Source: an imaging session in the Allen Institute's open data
# After the grating goes off: a burst, a pause and a rebound in the inhibitory cells of visual cortex

A striped pattern appears for a quarter of a second, and one might expect the inhibitory neurons of visual cortex to switch on with it. In this mouse only one in eight stayed on through the flash. Most grew quieter while the stripes were there. They became active as the stripes vanished, paused together, and became active again a third of a second into the blank screen, when there was nothing new to see.

That last wave, called the rebound here, reached between half and three quarters of the inhibitory cells, from just under the brain surface to the deepest level imaged. It was timed from the end of the stimulus, and it was twice as large when the mouse sat still. The few cells that did follow the grating lay mostly deep, leaned towards the opposite orientation to the majority, and gave the clearest report that the stimulus had changed.

## The circuit and the experiment

Other work has established that cortical inhibition comes from several families of cells. Parvalbumin (PV) cells inhibit the cell bodies of excitatory neurons and closely follow local activity. Somatostatin (SST) cells inhibit dendrites and other inhibitory cells, and respond well to large patterns. VIP cells inhibit SST cells and are recruited by arousal. Layer 1, the outermost layer, has its own inhibitory cells, many of them slow-acting neurogliaform cells.

Here all these families carried the same fast calcium indicator, jGCaMP8s, so any family name given to a group below is a guess. The recording covers 792 cell bodies in primary visual cortex of one adult male mouse, in eight planes 400 µm wide and 41 to 317 µm deep. The top two planes probably lie in layer 1 and the rest mainly in layer 2/3. Activity is given as ΔF/F, the percentage change in a cell's fluorescence. Each plane was imaged 9.5 times a second, but thousands of flashes falling at different moments between images reveal much finer average timing. Responses began within 20 ms of the recorded onset, too soon for visual cortex, so times from onset are probably a few tens of milliseconds short; intervals between waves are unaffected.

The mouse was at an early stage of learning to report visual changes. For an hour, a grating flashed for 250 ms every 750 ms, 4,797 times in all. On 270 occasions it switched between vertical and horizontal, and a prompt lick could earn water; on 21 of them the water came free. In the first half hour the mouse licked after 41% of changes, against 14% of comparable repeats. Then it gradually gave up: of its 45 earned rewards, only one came in the last 15 minutes. It ran for about three seconds in the whole hour. Otherwise it sat still or fidgeted, rocking its running disc by a centimetre or two. No pupil or eye measurements were available.

## A deep minority follows the grating

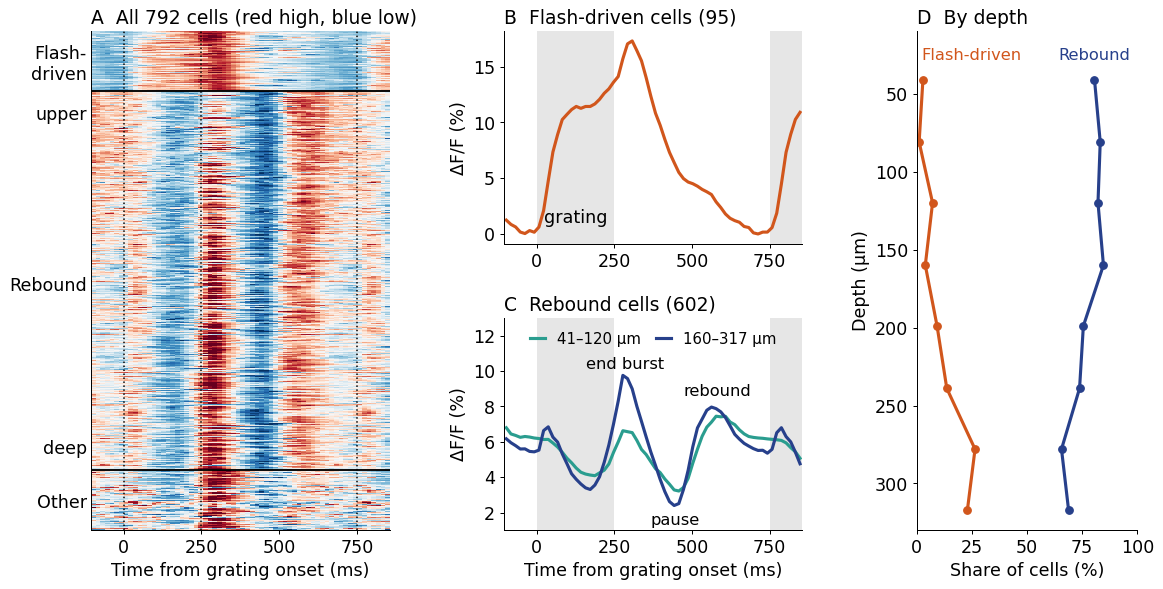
Ninety-five cells (12%) were reliably more active in the second half of the flash than just before it. These flash-driven cells rose by 11% ΔF/F on average, got most of the way there within 100 ms, held that level, and peaked again as the grating ended (panel B). They made up 21% of the cells at 239 µm and below, but only 3 of the 167 cells in the top two planes (panel D). A far larger number, 456 cells or 58%, were reliably less active during the flash than before it, although that earlier level includes the tail of the previous rebound.

The flash-driven group probably contains many SST cells. In other experiments, SST cells responded strongly to large gratings (Bugeon and colleagues, 2022), while high contrast suppressed VIP cells (Millman and colleagues, 2020). SST cells are also largely absent from layer 1. Some PV cells may belong to the group too. Whatever their identity, only a small part of the local inhibitory population seems to raise its activity throughout a repeated grating.

## The majority bursts, pauses and rebounds

Another 602 cells (76%) followed, on average, a sequence with three peaks (panel C). A small blip came about 35 ms after grating onset, mainly in the deeper cells, followed by a dip at 175 ms. A burst peaked at 285 ms, just after the grating ended. Activity then fell to its lowest point at 445 ms and rebounded to a peak at 575 ms. The rebound, which defines this group, averaged 4.5% ΔF/F from trough to peak. It showed in the group's activity on 93% of single repeated flashes when the mouse was still.

Depth changed the balance of the waves between upper rebound cells (41 to 120 µm) and deep ones (160 to 317 µm). The end burst grew from about 2% ΔF/F in the top plane to about 8% in the deepest. In the top plane the rebound was the highest point of the whole cycle, so these presumed layer 1 cells were most active in the middle of the blank screen.

The pattern belonged stably to individual cells: rebound sizes in two separate halves of the trials correlated at 0.93, and scrambled flash times produced at most three apparently responsive cells. A more serious concern is the neuropil, the mesh of inhibitory axons and dendrites around each cell, which carried the same waves. With its signal subtracted in full, a deliberately harsh correction, 430 of the 602 cells still rebounded. The rebound is therefore present in more than half of all the cell bodies, although 76% may be generous.

A pattern shared so widely probably reflects a common input. The likeliest source is a rise and fall of excitation from the thalamus and nearby excitatory cells, neither of which was recorded. The pauses could be a withdrawal of that excitation as much as active inhibition.

## The end of the grating sets the clock

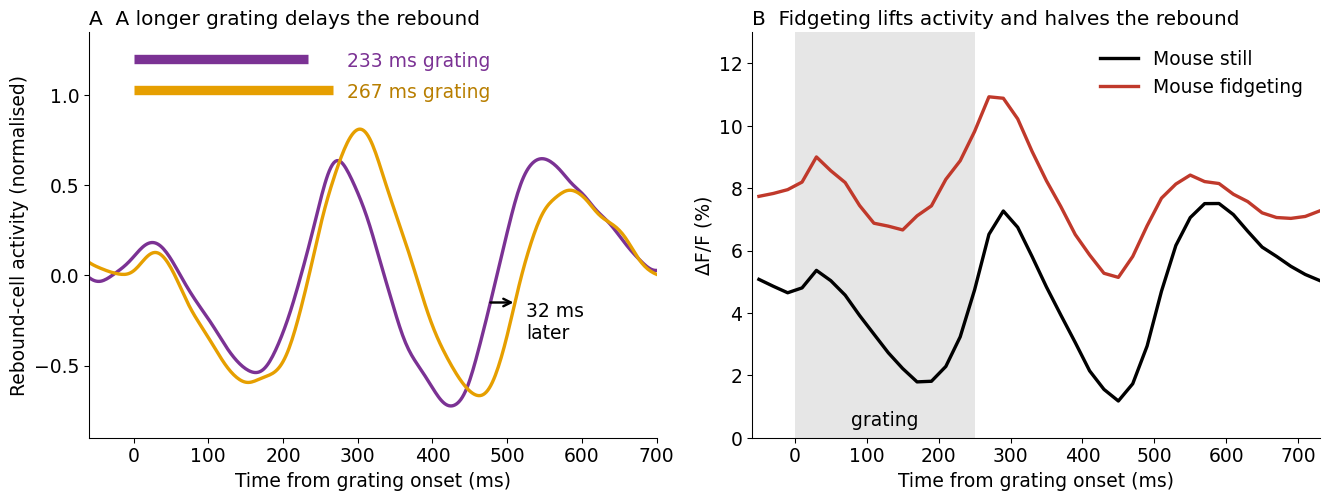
The three peaks lie 250 to 290 ms apart, which allows several readings. The onset of the grating might start an oscillation that then runs freely. The cells might be anticipating the next flash, as the activity of VIP cells between familiar images appears to do (Garrett and colleagues, 2020). Or the disappearance of the grating might trigger the rebound.

An irregularity of the display helps to separate these. Some flashes ran one screen frame short or long, giving 255 repeats of 233 ms and 243 of 267 ms. After the longer flashes, which lasted 33 ms more, the rebound came 32 ms later (95% interval 27 to 38 ms; panel A). The onset blip did not move, and full neuropil subtraction left the delay at 31 ms. The rebound thus keeps time from the end of the grating, reaching half height about 250 ms afterwards. Neither a free-running rhythm started at onset nor a clock counting from one onset to the next would behave this way.

The end burst is a mixture. Its falling edge moved by the full amount, 34 ms, but its rising edge moved by only 11 ms and began while the grating was still on. A simple interpretation is that each edge of the stimulus, on or off, evokes a brief excitation, a pause and a recovery. With a 250 ms flash, the recovery from the onset coincides with the response to the offset, which would help explain why the end burst is so large.

Mouse visual cortex is known to produce visually evoked oscillations at 3 to 5 Hz (Einstein and colleagues, 2017). Such rhythms have been tied to the loop between thalamus and cortex (Nestvogel and McCormick, 2022), and become prominent with familiar stimuli (Gao and colleagues, 2021). The rebound may be one cycle of that resonance, restarted by each edge. A slow offset response inherited from the retina or thalamus would also fit.

## The two groups prefer opposite orientations

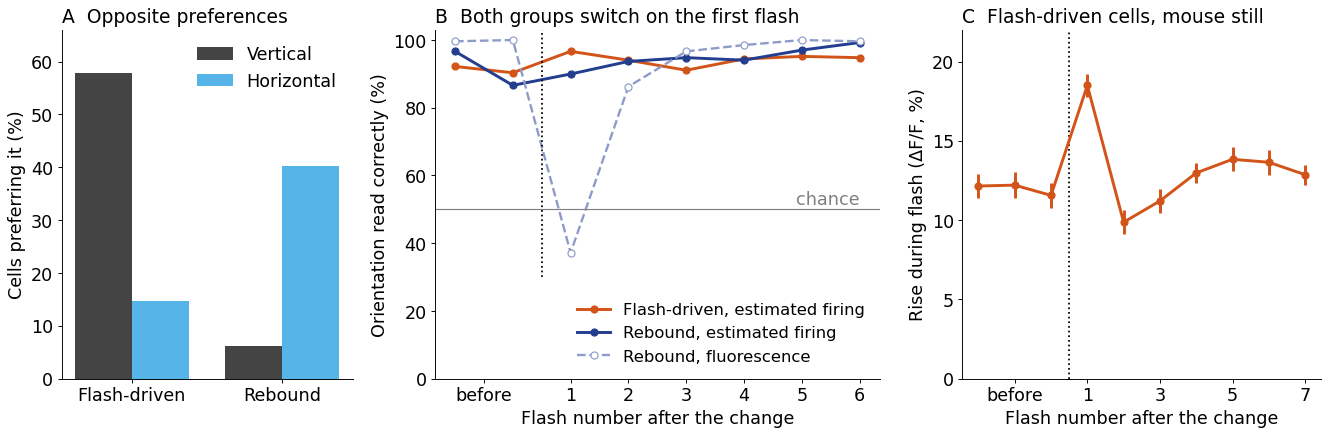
Neighbouring neurons in mouse visual cortex usually have mixed orientation preferences, yet each group here leaned strongly one way (panel A). Among flash-driven cells, 55 were more active during runs of vertical gratings and 14 during horizontal ones. Among rebound cells, 242 favoured horizontal and only 37 vertical. Averaged over the flash cycle, flash-driven cells stood at 10.3% ΔF/F for vertical and 4.5% for horizontal. Rebound cells stood at 4.6% and 6.6%.

The opposition held when the mouse was still and with or without neuropil subtraction. Cells kept their preferences from the first half of the session to the second (correlation 0.92). It need not be a general rule about vertical and horizontal, however. Each orientation came in two versions, rotated by 180°, which presumably differ only in where the stripes fall. Seventy of the 95 flash-driven cells distinguished at least one such pair. The bias could therefore reflect how these particular stripes covered this patch of the visual field.

One possible mechanism is that flash-driven cells inhibit the others, so that whichever grating drives them less releases the majority. SST cells do inhibit VIP cells, and in auditory cortex they strongly inhibit layer 1 cells (Abs and colleagues, 2018). The evidence here is weak. While the mouse was still, and with the stimulus accounted for, flash-driven cells and upper rebound cells varied in opposite directions (correlation −0.40). Most of this was slow, leaving only −0.13 from flash to flash within a run of one grating. The overall value became +0.13 without neuropil subtraction, and the deep rebound cells showed no such opposition (+0.04) despite sharing the horizontal bias. Differences in excitatory input remain an equally good explanation.

## A change boosts the flash-driven cells for one flash

Flash-driven cells responded more to a new orientation than to a repeated one (panel C). On 95 changes during which the mouse neither moved nor licked, they rose by 18.9% ΔF/F, against 12.4% on the preceding flashes, a gain of about half. Three quarters of the cells showed a gain. On the second flash the rise was only 9.9%, partly because it began from a raised baseline, and by the fourth it was back to normal. The rebound of the majority was not reliably altered by these changes.

The boost did not predict behaviour. In the first 45 minutes the rise was 16.2% on changes the mouse reported and 17.4% on those it missed. In the last 15 minutes, when the mouse ignored nearly everything, it was 18.8%. Nor did it grow with the number of repeats before the change, which ran from about 10 to 89. The probable mechanism is adaptation specific to one orientation: inputs used by the old grating weaken within a few flashes, and the new grating arrives through rested ones.

The rebound cells also registered the new stimulus on its first flash (panel B). In firing estimated from the calcium signal, the new orientation could be read from flash-driven cells on 97% of first flashes and from rebound cells on 90%, in trials not used to fit the readout. The fluorescence of rebound cells lagged, giving 37% on first flashes, 86% on second and 97% on third, most likely because calcium left by the old grating takes seconds to clear. Even so, it told a change from a repeat on 87% of trials, against 98% for flash-driven cells. Orientation could still be read from the whole population on 98% of flashes in the last 15 minutes, so the mouse did not stop working because these cells had lost the stimulus.

## Small movements rouse inhibitory cells and halve the rebound

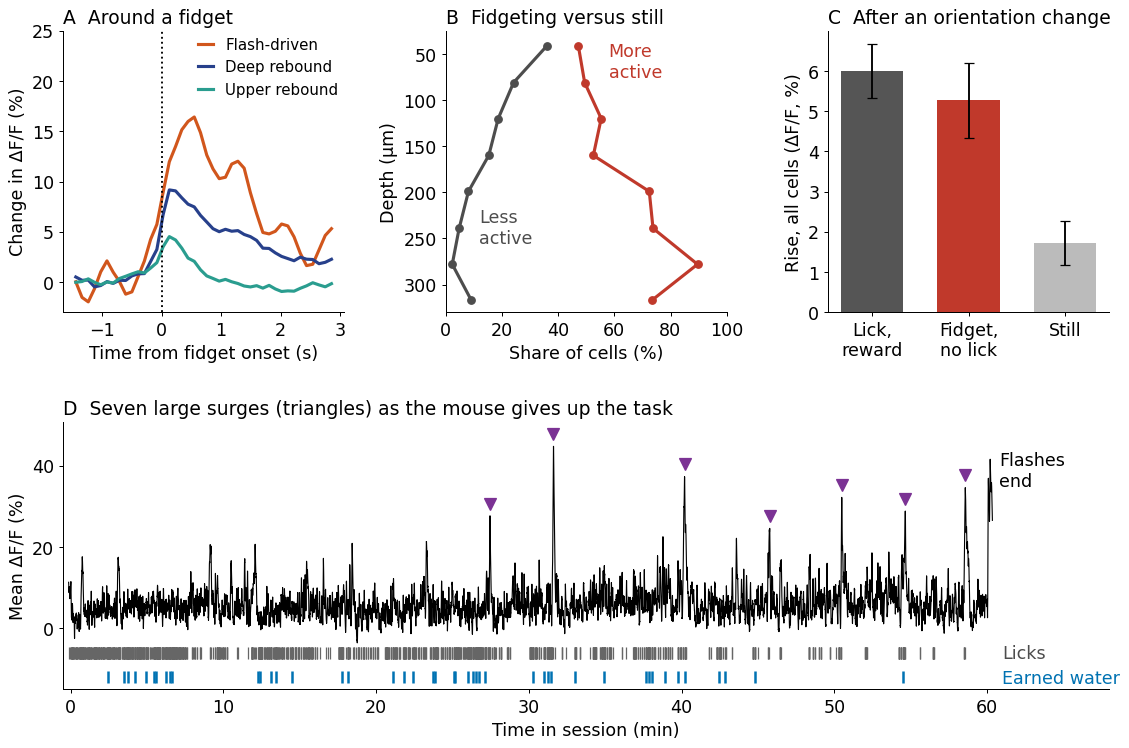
This mouse did not need to run to change its cortex. At the start of a fidget, 627 cells (79%) became more active and only 25 less so. Fidgets without any licking raised the population by the same amount, 7% ΔF/F. Upper rebound cells gave a brief response that was over within about a second. Flash-driven cells peaked later, at about half a second, and more than three times as high (panel A, where their ripples are responses to the flashes).

Over whole periods of fidgeting, depth mattered (panel B). At 239 µm and below, 80% of cells were more active than during stillness and 5% less active. The top two planes were divided, with 49% more active and 29% less. This contrast survived without neuropil subtraction, although small shifts of the brain during movement could contribute. It fits the finding that subtypes of neurogliaform cells differ in whether they favour active or quiet states (Bugeon and colleagues, 2022).

Movement affected the two temporal patterns differently. In flash-driven cells it added to activity without enlarging the visual response: their level during the flash doubled, from 8% to 18% ΔF/F, while the rise caused by each flash stayed at 11 to 12%. In rebound cells it cut the rebound from 5.7% to 2.8% (second figure, panel B), and did so in every quarter of the session. The rebound returned to nearly full size within a second and a half of the last movement. Giving up the task mattered much less: during stillness the rebound grew only from 5.1% in the first quarter to 6.1% in the last.

Movement also accounts for most of what looks like a response to success (panel C). Within about a second of a change that the mouse reported for water, the population rose by 6.0% ΔF/F. It rose by a similar 5.3% when the mouse fidgeted but did not lick, and by 1.7% when it stayed still. A plausible mechanism is that movement brings acetylcholine and steady excitation to cortex and thalamus, raising inhibitory activity and damping the tendency to rebound.

## Rare surges favour a different set of cells

Seven times, all after the 27th minute, the mean activity of the whole population climbed from its usual 6% ΔF/F to between 25% and 45%, in surges lasting 6 to 15 seconds (panel D). Smaller versions occurred throughout the session. All seven came with movement, two with the mouse's brief runs and five with fidgeting. Each followed licking within a few seconds, and four peaked within 13 seconds of a drop of water. At least 95% of cells brightened each time, which argues against the brain simply shifting out of focus.

The surges were not simply enlarged fidget responses. The pattern across cells was similar from one surge to the next (correlation 0.79) but less like the pattern at the start of a fidget (0.3) or during sustained fidgeting (0.5). Flash-driven cells, the strongest responders to fidgets, rose by just 15% ΔF/F, against 30% for the rest, a gap that narrowed without neuropil subtraction. About forty cells rose by more than 75%, and only one of them was flash-driven. A similar pattern (0.71) appeared about two seconds after the final flash and lasted until the recording ended, although that is a single observation.

These may be abrupt arousals in an increasingly idle animal, with neuromodulators driving VIP cells that in turn hold back SST cells. Without the pupil or a view of the body, that is a guess, and grooming after a drink or shifts of posture could produce the same events.

## What this session suggests

In this one mouse, a small, mostly deep set of inhibitory cells followed the grating and responded more strongly when it changed. A much larger set marked the moment the grating ended and echoed it about 300 ms later, most strongly at rest. Both sets carried its orientation from the first flash. Activity between flashes is easily read as expectation of the next stimulus, but here the rebound kept time with the end of the last one and is most simply an after-effect of it. Whether that echo fades or grows as the mouse learns, and which molecular families carry it, would take other sessions and identified cells to settle.

